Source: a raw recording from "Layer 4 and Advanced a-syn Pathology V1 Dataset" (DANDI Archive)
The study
Alpha-synuclein preformed fibrils, which seed Lewy-like aggregates, were injected into mouse primary visual cortex (V1). Neuronal calcium was then imaged there in vivo, in layer 4 at 3-6 months and in another mouse line at an advanced stage of pathology.

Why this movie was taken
It is one of many runs collected to follow V1 activity after injection, and was not chosen for what it shows. It is a spontaneous run (session spont01) from live Scnn1a-Cre:GCaMP8s mouse 1302, 6 months after injection; whether it received fibrils or was a control is not stated. Two-photon imaging of GCaMP8s, mainly in layer 4 excitatory neurons; it brightens when they fire and does not label aggregates. Left: fluorescence, fixed contrast. Right: same field, dF/F above each pixel's 30th percentile in this clip, black 0% to white +121%; fine speckle is noise, embossed edges are tissue motion. The clip covers 59.6 s of a longer run: 150 frames, 0.4 s apart, each averaging four raw frames (10 Hz), so faster changes are blurred. Frames were rigidly aligned (up to 3 px), smoothed and downsized; bleaching was not corrected. Scale not recorded; orientation may be rotated or mirrored.

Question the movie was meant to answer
Without a visual stimulation run, which cells in this field change in calcium signal, if any, how often, and are changes shared between cells?

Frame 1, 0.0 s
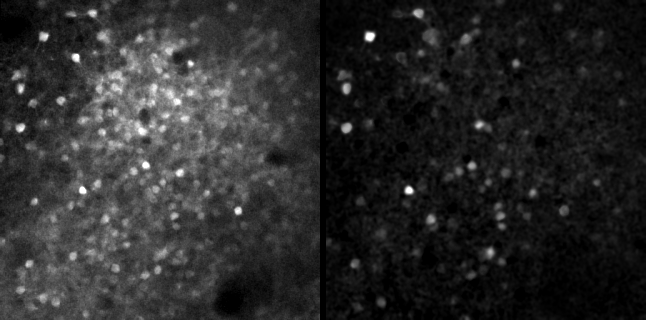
These are mainly layer 4 excitatory neurons of mouse primary visual cortex, whose cell bodies sit in a mesh of dendrites and axons. Layer 4 is the main target of visual thalamic input and passes it on through recurrent connections and to the upper layers. Even without a stimulation run, thalamic drive, recurrent input and behavioural state can make these cells fire. Spikes open voltage-gated calcium channels, and GCaMP8s brightens as calcium enters, then dims over hundreds of milliseconds or longer as it is cleared. The run asks which neurons do this, how often, and whether together. Aggregates are unlabelled and treatment is unstated, so pathology cannot be read here.

The network is already sparsely active: a few scattered somata stand far above their own baselines, perhaps two dozen more are modestly raised, and most cells and the neuropil stay near baseline, so there is no network-wide surge. One active neuron's elevated signal extends into a process, probably a dendrite. Resting brightness is a poor guide to activity: one very bright soma shows only a faint dF/F outline, suggesting high baseline calcium, more indicator, or slight motion. The dark gaps are probably blood vessels. One frame cannot tell rising from decaying calcium, or shared input from coincidence.

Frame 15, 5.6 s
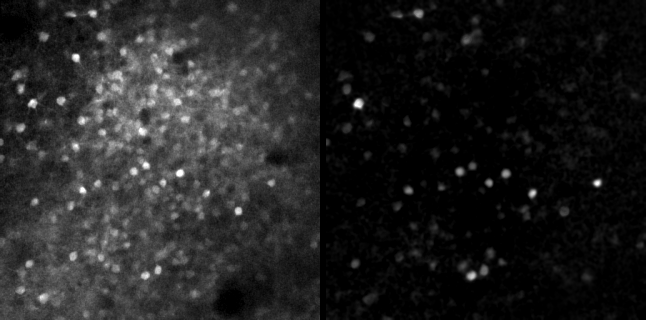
Activity has passed from one sparse set of neurons to another, with partial overlap. The most active neuron at one edge of the field decays over several seconds without an obvious rebound, so its firing has probably tapered off. Between 0.8 and 2.8 s, several scattered mid-field neurons and a small cluster farther away brighten, but not in one step: some are up by 1.2-1.6 s, one mid-field cell jumps only at 2.4 s, and the brightest cluster cell climbs gradually to its peak near 4 s. Most then stay raised to 4.8 s, longer than GCaMP8s usually takes to clear calcium after a brief burst, so they probably kept firing; some are fading by 5.6 s. Their overlapping rise, with quiet cells between them, fits shared input to a subset or recurrent coupling, but one episode could be coincidence.

Timing also differs between cells: one neuron flares from 0.4 s, with its proximal processes visible, dims by 2.8 s, then brightens again by 5.6 s, indicating separate bouts of firing. Neuropil signal rises and falls by up to about a tenth within a second and is low again now. The same somata stay sharp and in place, so easing of diffuse activity is likelier than axial motion.

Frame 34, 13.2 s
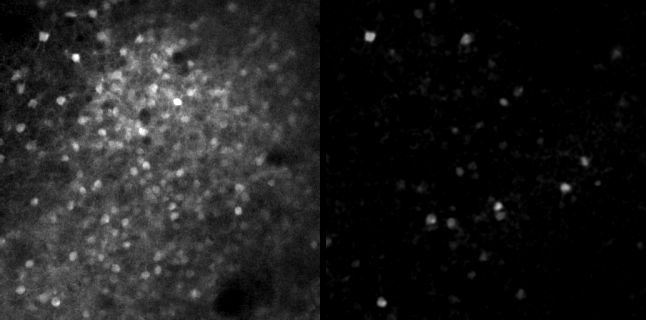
Sparse activity has turned over again: the episode that began near 1-2 s has ended and other neurons are now firing. The mid-field group fades mostly between 5.6 and 9.6 s, but its partners do not stop together. The brightest cell of the distant cluster dips near 8 s, rises again by 9.6 s and stays bright until 11.2 s, while its neighbour has faded by about 8 s, so any shared drive set neither a common duration nor a common second bout. A dense-area neuron climbs from faint at 8.0 s to a plateau at 10.0-11.2 s, then dims to a weak signal by 13.2 s, slow enough to suggest accumulating spikes rather than one brief burst.

Neuropil calcium signal rises modestly by 6.8 s, when a branched process, probably a dendrite, appears briefly, and falls by nearly a fifth between 10.8 and 12.0 s before partly recovering. The somata stay in focus through the fall, so less diffuse input is the likelier reason. From 12.0-12.4 s about six scattered neurons then begin to brighten within roughly a second; one is the edge neuron that was most active at 0.0 s, now in a second bout. Their close onsets fit shared input to a subset, although one coincidence cannot show it.

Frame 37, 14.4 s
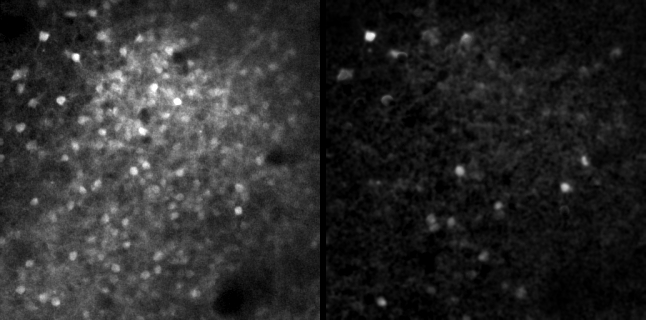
Diffuse calcium signal now rises through the neuropil while most somata stay near baseline. It is low at 13.6 s, begins to lift at 14.0 s and is about 16% higher over most of the field by 14.4 s, whereas the large vessel-like gap stays dark. Neuropil signal pools many dendrites and axons; in layer 2/3 of mouse V1 its stimulus-independent changes are coherent over at least 200 micrometres (PMC5519560), so shared input or a state change could raise it without making most cell bodies fire. Running alone is an uncertain cause, because in darkness most V1 excitatory cells barely respond to it (PMC5030095). Crescent-shaped edges show that the tissue slid slightly sideways, but quiet somata keep their sharpness and their contrast, so a focus shift is unlikely to account for most of the rise.

Individual neurons do not follow this common change. One mid-field soma climbs steadily from 13.2 to 14.4 s, starting before the neuropil rise, which suggests continued firing. Two distant somata stay bright, while a neighbouring pair and a cell near the field edge fade. Any shared drive is therefore not recruiting the active somata uniformly.

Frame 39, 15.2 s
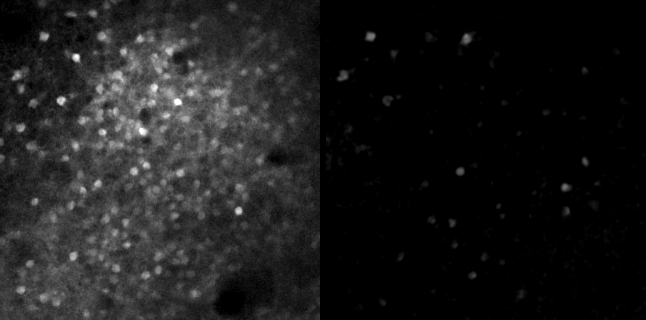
The diffuse signal collapses within 0.8 s. Neuropil is already lower at 14.8 s and sits at or below baseline across nearly the whole field by 15.2 s. A brief wave of input could end this fast, since GCaMP8s can clear within hundreds of milliseconds. The same somata remain in place and equally sharp, and quiet ones keep most of their excess over the surrounding neuropil, so what is lost is mainly the diffuse component. That favours a pulse of dendritic and axonal activity ending, rather than tissue leaving the focal plane, though without a calcium-insensitive label a small axial shift cannot be excluded.

The mid-field soma, the two distant somata and a few near one edge of the field stay above baseline, so their calcium probably remains high. Some diffuse light overlaps every cell body, so their dimming together with the field cannot be read as less firing. One of the edge cells holds its signal better than its neighbours and briefly shows a process, probably a dendrite, at 14.8 s, suggesting continued firing. A soma near the opposite edge fades almost completely. Two faint somata appear by 14.8 s and persist.

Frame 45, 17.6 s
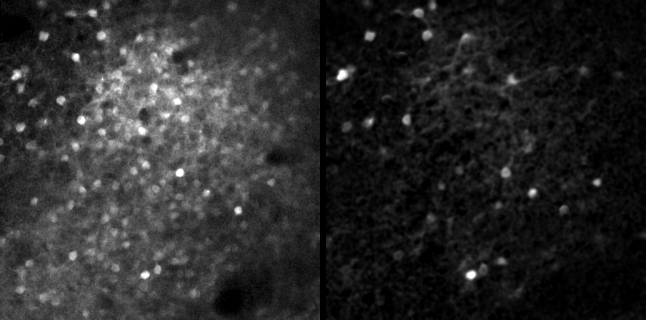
Sparse firing passes to new neurons again, at first in a staggered sequence. One soma far from the mid-field group starts to brighten at 15.6 s, when neuropil signal is at its lowest, is strong by 16.0 s and stays high. A field-wide brightening cannot explain that, so it is probably sustained firing. Two more neurons rise between 15.6 and 16.4 s, and a mid-field cell builds more slowly from 16.0 s. Meanwhile the earlier mid-field soma fades steadily, as calcium is cleared after firing slows. These onsets are close but not synchronous, and neighbours stay quiet.

Neuropil signal flickers up, drops at 16.8 s, then rises by about a fifth into a thread-like mesh of dendrites and axons at 17.6 s. The sharp processes argue against lost focus. Within that same frame several scattered somata also brighten, including a mid-field cell and one at the border of the dense area that were at or near baseline just before, and both stand well above the local mesh. Diffuse input and a subset of cell bodies therefore seem to be recruited together here, the first hint since the start of the clip that the two are linked. One bright soma now shows an apex and a trailing process, probably a dendrite.

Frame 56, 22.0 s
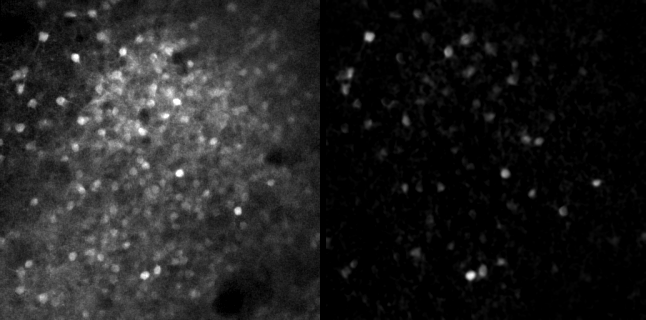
The recruitment that began with the neuropil rise broadens, then breaks up into separate cell histories. By 18.0-18.8 s about two dozen of some 340 detectable somata are active, many of them in the dense part of the field, while the dendritic mesh stays bright. Overlapping onsets in somata and neuropil fit input shared by part of the network, but most neurons stay quiet. A mid-field soma jumps to its peak by 18.4 s and then dims slowly through 22.0 s, as if a strong burst gave way to declining firing while calcium was cleared. One dense-area neuron, with a connected process that is probably a dendrite, stays raised until 21.2 s, after the neuropil has dropped back near baseline at 19.6-20.0 s. That persistence favours firing over a passing brightening, though crescent edges mean slight motion could still affect amplitudes.

Two neurons near one edge, having faded from their 17.6 s levels, brighten again to a peak at 21.2 s; one starts climbing by 20.4 s, the other slightly later. This suggests renewed bouts, perhaps from shared input, but one coincidence cannot establish coupling. A distant soma stays bright throughout, consistent with sustained firing, while its neighbour rises only late.

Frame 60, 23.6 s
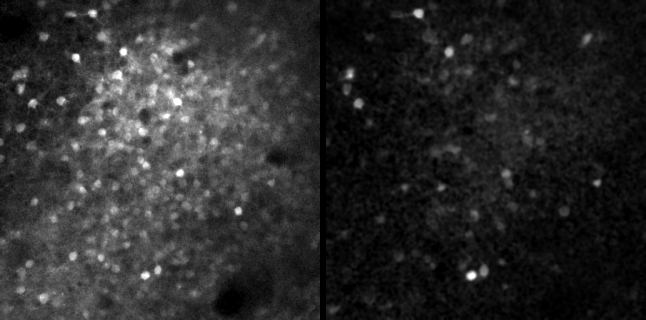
Activity passes between neighbouring neurons again, with mixed kinetics. One soma in the dense part of the field jumps to its peak at 22.4 s, its proximal processes visible, then slowly dims but is still raised at 23.6 s. This fits a burst followed by calcium clearance, perhaps slowed by residual spiking. Near the field edge, a soma and its connected process, probably a dendrite, climb by 22.8 s and stay high. Another soma there rises more gradually, while a third, bright until 22.4 s, fades almost completely by 23.6 s. Nearby cells thus start and stop separately, so any shared input is not setting a common time course.

The mid-field soma keeps dimming, whereas the distant soma stays strongly bright, extending its probable sustained firing.

Diffuse neuropil signal lifts only at 23.6 s, mostly through the middle of the field, after these somatic changes had begun. It cannot explain them; one frame cannot separate diffuse input from focus drift.

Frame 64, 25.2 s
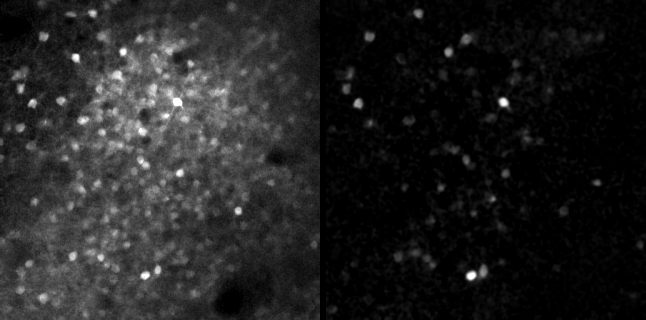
One neuron in the dense part of the field begins a strong, sustained bout of firing. Its soma is near baseline at 23.6 s, clearly raised at 24.0 s, close to its peak by 24.4 s and still very bright at 25.2 s, with a short proximal process, probably a dendrite, visible. Surrounding neuropil signal falls over the same period, so a field-wide brightening cannot explain the rise. The plateau, following an onset within about 0.8 s, suggests a burst followed by continued spiking. This cell was already bright in raw fluorescence, so bright resting cells can still fire strongly.

Its neighbours mostly do not join it. A faint mid-field pair appears at 24.0 s and persists, and another neuron rises from 24.4 s. Near the field edge, the process beside the active soma fades by 24.4 s and its soma dims, while another soma brightens abruptly at 25.2 s. The distant soma stays bright. Onsets therefore remain staggered, and the 23.6 s neuropil lift was brief.

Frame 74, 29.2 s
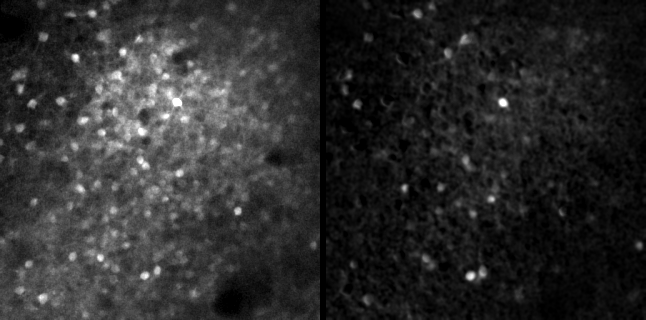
One neuron in the dense part of the field holds its calcium high for the whole interval, extending the bout that began at 24.0 s to about 5 s. GCaMP8s would normally dim well within that time after a single burst, so the cell probably kept spiking; its signal is near the display limit, so modest rate changes could be hidden. The distant soma and its neighbour also stay raised.

Other cells follow their own courses. One soma near the field edge dims by 26.4 s and brightens again at 27.2 s, while another far from it appears at 26.4 s and is brighter by 29.2 s. A mid-field soma brightens at 28.0-28.4 s, peaks at 28.8 s and is already weaker at 29.2 s, a short bout rather than a plateau.

Diffuse neuropil signal rises broadly at 28.8 s and holds at 29.2 s, leaving many somata as dark holes. That is what added dendritic and axonal calcium would look like around cell bodies that stay quiet. Embossed edges show slight sideways motion, but the raw somata are no blurrier and keep their contrast, so a focus shift is not needed to explain the rise. Somata that brighten only with it remain uncertain.

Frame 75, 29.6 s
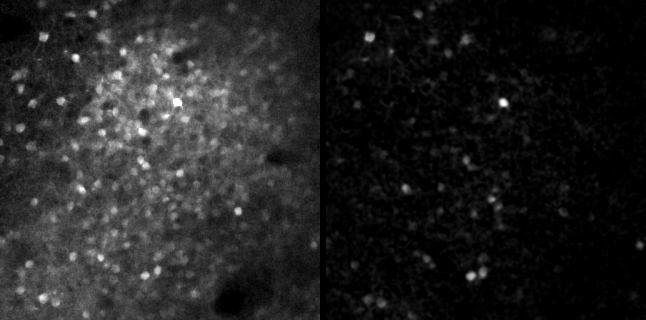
The diffuse neuropil signal drops by about a tenth within 0.4 s, back near its usual level. The somata look the same before and after, in sharpness, place and contrast, so the tissue need not have changed focal plane; a brief diffuse input that has ended, followed by fast GCaMP8s decay, is the simpler reading, though slight motion remains possible. Several somata near the field edges dim with it, and because diffuse light overlaps them their loss cannot be read as less firing.

One neuron near an edge does the opposite: its soma goes from about 20% to nearly 70% above baseline as its surroundings darken, and thin processes, probably dendrites, show near it. A new burst is likely, since GCaMP8s rises well within one frame and a falling background cannot produce it. It is the edge neuron that was strongly active at the start of the clip, so it fires in repeated bouts. A fainter soma near the opposite edge also appears.

The neuron in the dense part of the field and the distant pair stay bright through the drop, so their high calcium does not depend on the diffuse signal, consistent with continued spiking.

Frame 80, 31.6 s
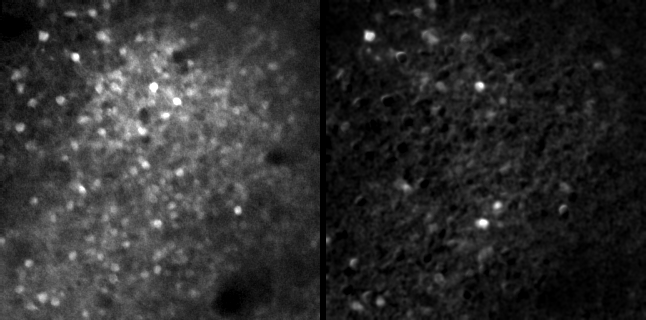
Two long bouts of firing end as other neurons start. The dense-area neuron, active since 24.0 s, dims steadily from 30.0 s and is faint by 31.6 s, as expected when spiking slows and calcium is cleared over about 2 s. The distant pair fades earlier, mostly by 30.8 s, and does not recover when neuropil signal lifts at that time, so lost focus alone is unlikely. Their nearby endings could reflect waning shared input, or coincidence.

A mid-field soma builds from 29.6 s as its close neighbour fades, suggesting independent spiking. At 31.6 s two widely separated somata flare, one in the dense area after a faint rise at 31.2 s, the other within a single frame. Embossed edges show tissue motion, but such strong, confined signals favour bursts; one near-coincidence cannot show common drive.

The edge neuron that brightened at 29.6 s remains raised through changes in neuropil signal, strengthening the case for real firing there.

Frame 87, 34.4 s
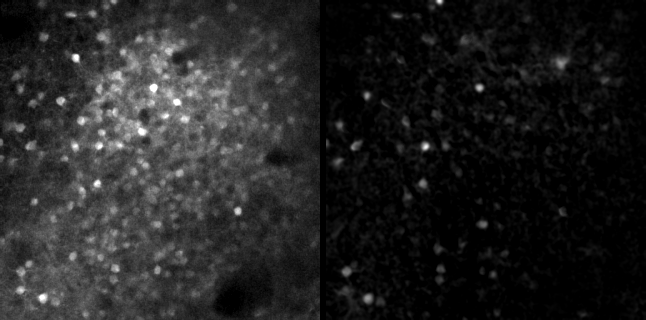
A new, scattered set of neurons starts firing almost together, one of the tightest group onsets so far. Between 32.8 and 33.6 s about a dozen somata brighten, most of them within the single 33.2 s frame: several near one edge, a mid-field cell and others farther away. The tissue is visibly smeared at 32.8 s, so refocusing could reveal faint cells, but the strongest edge neuron jumps from about 30% to over 100% above baseline with sharp processes, far more than refocusing explains. Shared input to a subset is therefore plausible. That neuron then dims quickly by 34.4 s, as after a brief burst. Another mid-field soma joins only at 34.0 s and is still bright at 34.4 s as neuropil drops, favouring real firing.

Other cells run on their own schedules. At 32.0 s another neuron near the same edge has already flared, and it stays bright until 33.2 s. Of the 31.6 s pair, the dense-area neuron holds near its peak to 33.6 s; its partner holds to 33.2 s and is well down by 34.0 s. The mid-field soma that built up before 31.6 s had nearly halved by 32.0 s and is faint by 33.6 s. Such different durations argue against tightly shared drive.

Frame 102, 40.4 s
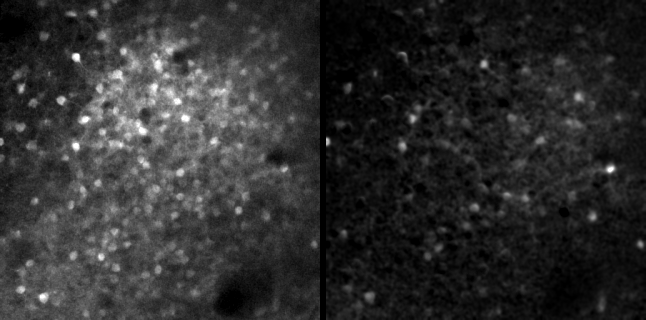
The network passes through its quietest spell so far before firing resumes in another staggered set of neurons. Neuropil is about a fifth below its usual level at 35.2-35.6 s, lifts briefly at 36.0 s and is low again to 36.8 s, while only a handful of the 340 or so detectable somata stay active. Cell bodies remain in focus and quiet ones keep their contrast, so this is probably a real lull in diffuse activity. Within it, the dense-area neuron fades gradually and is nearly gone by 37.6 s, as expected from calcium clearance after spiking slows.

Two neurons brighten against that low background: one mid-field soma strengthens by 36.4 s, peaks near 37.6 s and fades by 39.2 s, while an edge soma appears at 36.4 s and stays raised to 40.4 s. The whole field is smeared by motion at 37.2 s, so that frame says little about single cells. Another neuron builds from 37.6 to 39.2 s straight through the 38.4 s neuropil dip, which favours accumulating spikes.

At 40.4 s a soma beside a vessel-like gap is strongly bright, having been inconspicuous at 39.2 s, probably a burst. Neuropil has risen again, with embossed edges. A formerly bright resting soma now sits below baseline, so lost focus or lower calcium are both possible.

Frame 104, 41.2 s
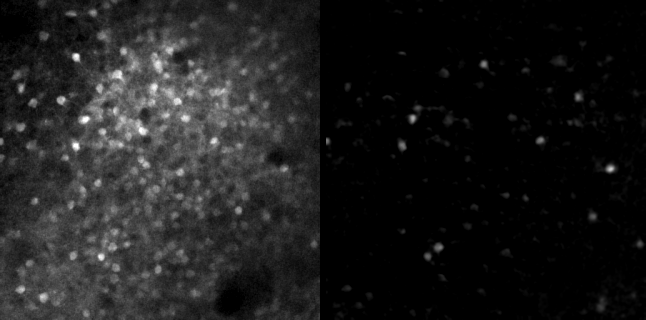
A few neurons keep their calcium high while the diffuse neuropil signal collapses. It eases slightly by 40.8 s, then falls by about an eighth, to or below baseline across the field, by 41.2 s as raw fluorescence dims. The same somata stay sharp and in place, so loss of diffuse activity is likelier than axial motion, though small amplitude losses in somata still cannot be read as less firing because diffuse light overlaps them.

Two adjacent somata far from the dense area have related but unequal courses. The first was already bright at 39.6-40.0 s, eases at 40.4 s and strengthens again at 40.8 s; its partner climbs modestly from 40.0 to 40.8 s. Both remain clear at 41.2 s as their surroundings darken, so both are probably firing, but they did not start together. A mid-field soma also strengthens modestly and persists.

The neuron beside the vessel-like gap stays bright through 40.8 s and is only somewhat dimmer at 41.2 s, supporting a real burst with calcium still being cleared or continued spiking. An edge soma fades sharply only with the collapse, so its decline is ambiguous.

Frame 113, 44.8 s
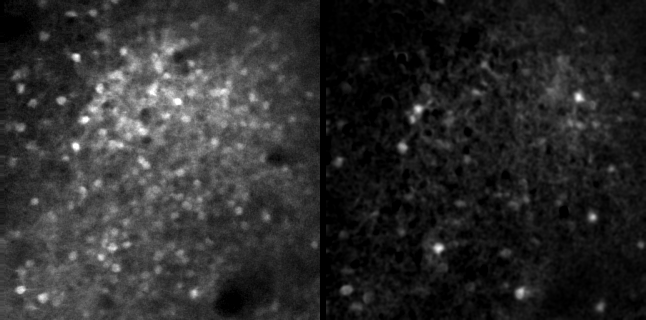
Several neurons build up calcium over seconds while an earlier burst winds down. A neuron at the border of the dense area climbs to a peak near 43.2 s and stays bright through 44.0 s, although neuropil falls to baseline, so sustained firing is likely; it is dimmer by 44.8 s. Two well-separated somata on the far side of the field also strengthen, one mostly by 43.2 s, the other more gradually, and a neuron beside the large vessel-like gap emerges by 42.4 s. Their overlapping but unequal rises permit shared input without establishing it. The neuron beside the smaller gap fades from 43.6 s and is faint by 44.8 s, consistent with calcium clearance.

The adjacent pair separates: both fade, then only one flares at 44.8 s, weakening the case for tight coupling.

Neuropil rises broadly at 44.8 s, with dark somata and blurred raw fluorescence, so focus shift probably contributes. One hazy patch was already present at 43.6-44.0 s, perhaps local dendritic or axonal activity, or an out-of-focus cell.

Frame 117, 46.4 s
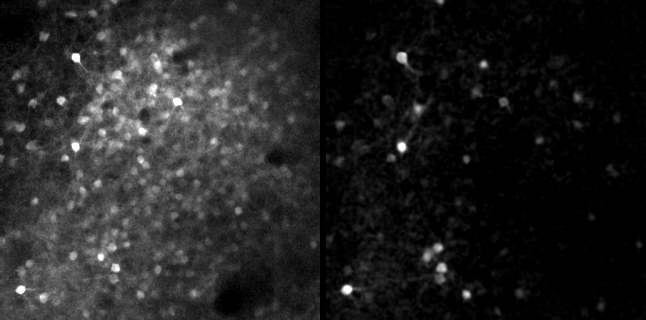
Firing shifts toward neurons on one side of the field while those on the opposite side wind down. In the dense area, a soma brightens by 45.2 s and holds through 46.0 s, dimming somewhat by 46.4 s. Near the field edge, another neuron goes from at or below baseline at 45.2 s to clearly raised at 45.6 s and brighter still at 46.4 s. Its signal continues into a curved process, probably a dendrite, so a burst with continued spiking is likely. Two already raised neurons, far apart, strengthen as well, one by 46.0 s and one abruptly at 46.4 s, while in a small cluster the brightest soma dims as two neighbours rise.

These onsets spread over more than a second, so shared input remains possible but is not synchronous. On the opposite side, three somata, including the one beside the large vessel-like gap, fade.

Neuropil falls most completely on that fading side, and uneven tissue displacement could exaggerate the contrast. A ring-shaped soma with a short process that appears at 46.4 s is the dense-area neuron that fired from 24 to 30 s. It also brightens in raw fluorescence, so a weak new bout is likelier than another cell coming into focus.

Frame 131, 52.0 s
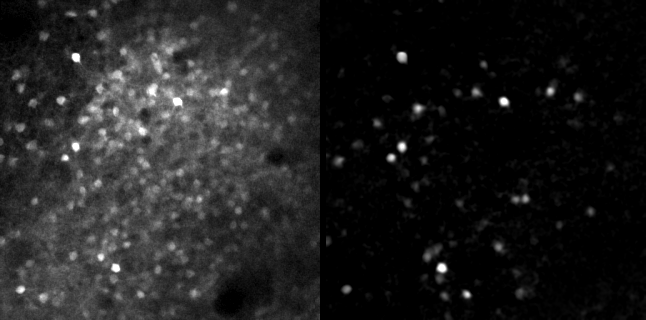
A broader set of neurons now starts firing within about two seconds, the clearest shared episode since 33 s. It follows a lull: from 46.8 to 48.0 s neuropil falls to about a fifth below its usual level and active somata become few, while cell bodies stay in focus, so diffuse activity probably eased. Neuropil then rebounds as some fourteen somata brighten by 49.2 s, among them the dense-area neuron active at 24-30 s, another farther across the dense area, and an adjacent mid-field pair. Most stay raised at 50.0 s, when neuropil falls back near baseline, so real firing is likely. The 49.2 s neuropil rise reveals sharp dendrites, making shared input plausible, though motion is not excluded.

The cells still keep separate courses. The pair's first member leads and then dims, while its partner catches up by 50.0 s. One neuron becomes bright beside an already active soma at 50.0 s, and a cluster neuron jumps close to its peak at 50.4 s. The dense-area neuron holds near its peak, suggesting continued spiking. The edge neuron with the curved process, weak at 48.0 s, strengthens again and stays bright. A distant corner soma also recovers, peaking at 49.2-49.6 s, and wanes mainly after 51.2 s.

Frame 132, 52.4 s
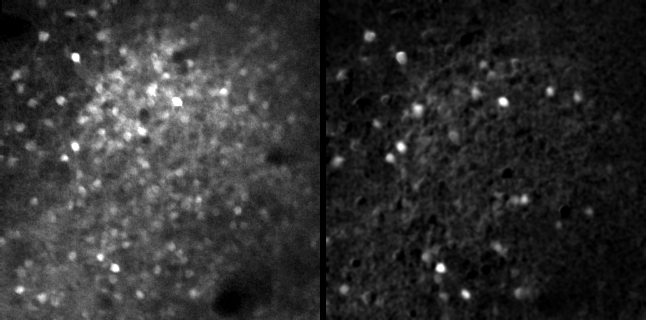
The neurons recruited since about 49 s mostly keep their calcium high while a diffuse signal rises around them. The strongly bright dense-area neuron, the adjacent bright pair at the dense area's border and the brightest cluster neuron barely change as neuropil goes from near baseline to a faint mesh, about 17% higher, within 0.4 s, consistent with continued spiking or calcium still clearing. Several quiet somata turn into dark holes with crescent edges and cells shift slightly, so the tissue slid sideways. Sideways motion makes the crescents but cannot lift the whole field, and quiet somata keep their contrast, so dendritic and axonal calcium is the likelier main source of the mesh. Movement of the animal could have driven both, but behaviour was not seen.

One neuron near a field corner departs from the common change: its soma goes from near baseline to strongly bright, far more than its surroundings, and brightens in raw fluorescence too. A new burst is likely. A fainter dense-area soma also appears. In the mid-field pair, one member dims while its partner stays bright, so the two again diverge, though motion could contribute.

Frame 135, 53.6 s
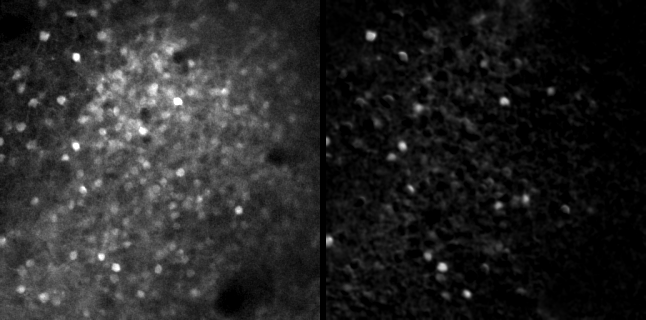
The episode that began near 49 s now starts to wind down unevenly. One dense-area neuron stays strongly bright through 53.2 s, then dims only modestly, as does the brighter cell of the adjacent pair, so both probably still spike or are clearing calcium. Several others fade more, including two somata across the dense area and one at a field edge. A border neuron shows a connected process, probably a dendrite, at 52.8 s before dimming.

New firing starts meanwhile. A soma beside the mid-field pair is faint at 52.8 s, bright by 53.2 s and still raised at 53.6 s despite falling neuropil signal, favouring a burst. An edge soma also strengthens, though it is cut off by the field boundary.

Neuropil eases by about a tenth, most completely on one side, as diffuse activity recedes. Some signals become crescents, so the tissue has slid sideways, which probably exaggerates individual losses. The bright resting neuron with the curved process is now just an edge, but it had been dimming steadily since 52.0 s, so its firing has probably slowed as well.

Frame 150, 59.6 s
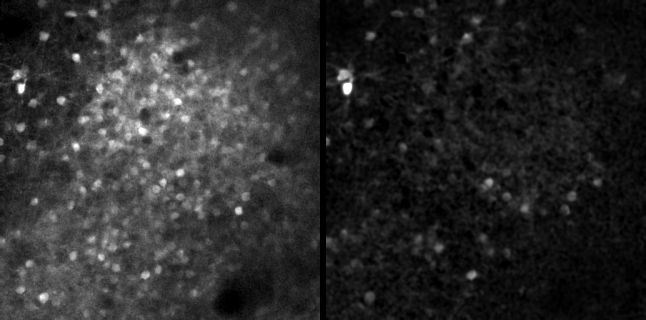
Two adjacent neurons near a field edge fire in the strongest burst of this interval, one shortly after the other, after the network had quietened. The lower cell is weakly active at 57.6-58.0 s, climbs steeply from 58.8 s and exceeds the dF/F limit by 59.2-59.6 s; the upper is near baseline until 59.2 s and becomes strongly bright only at 59.6 s. A process runs from the lower soma and thin processes cross the area around the upper one from 58.8 s, probably dendrites filling with calcium. Neuropil also lifts modestly, but far too little to explain this. The lag of about 0.8 s fits local coupling or a shared input that recruits them in turn; one event cannot distinguish these, or coincidence.

Before that, the 49 s episode ends: the dense-area neuron and several others fade largely by 55.6 s, while neuropil fluctuates gently around or below its usual level to 59.2 s. A mid-field soma flares at 54.4 s and soon dims. A corner neuron stays bright through 58.4 s, consistent with sustained spiking, then wanes, while a few mid-field cells remain weakly raised.

Across the clip, activity is sparse and mostly staggered, with occasional partial overlap.

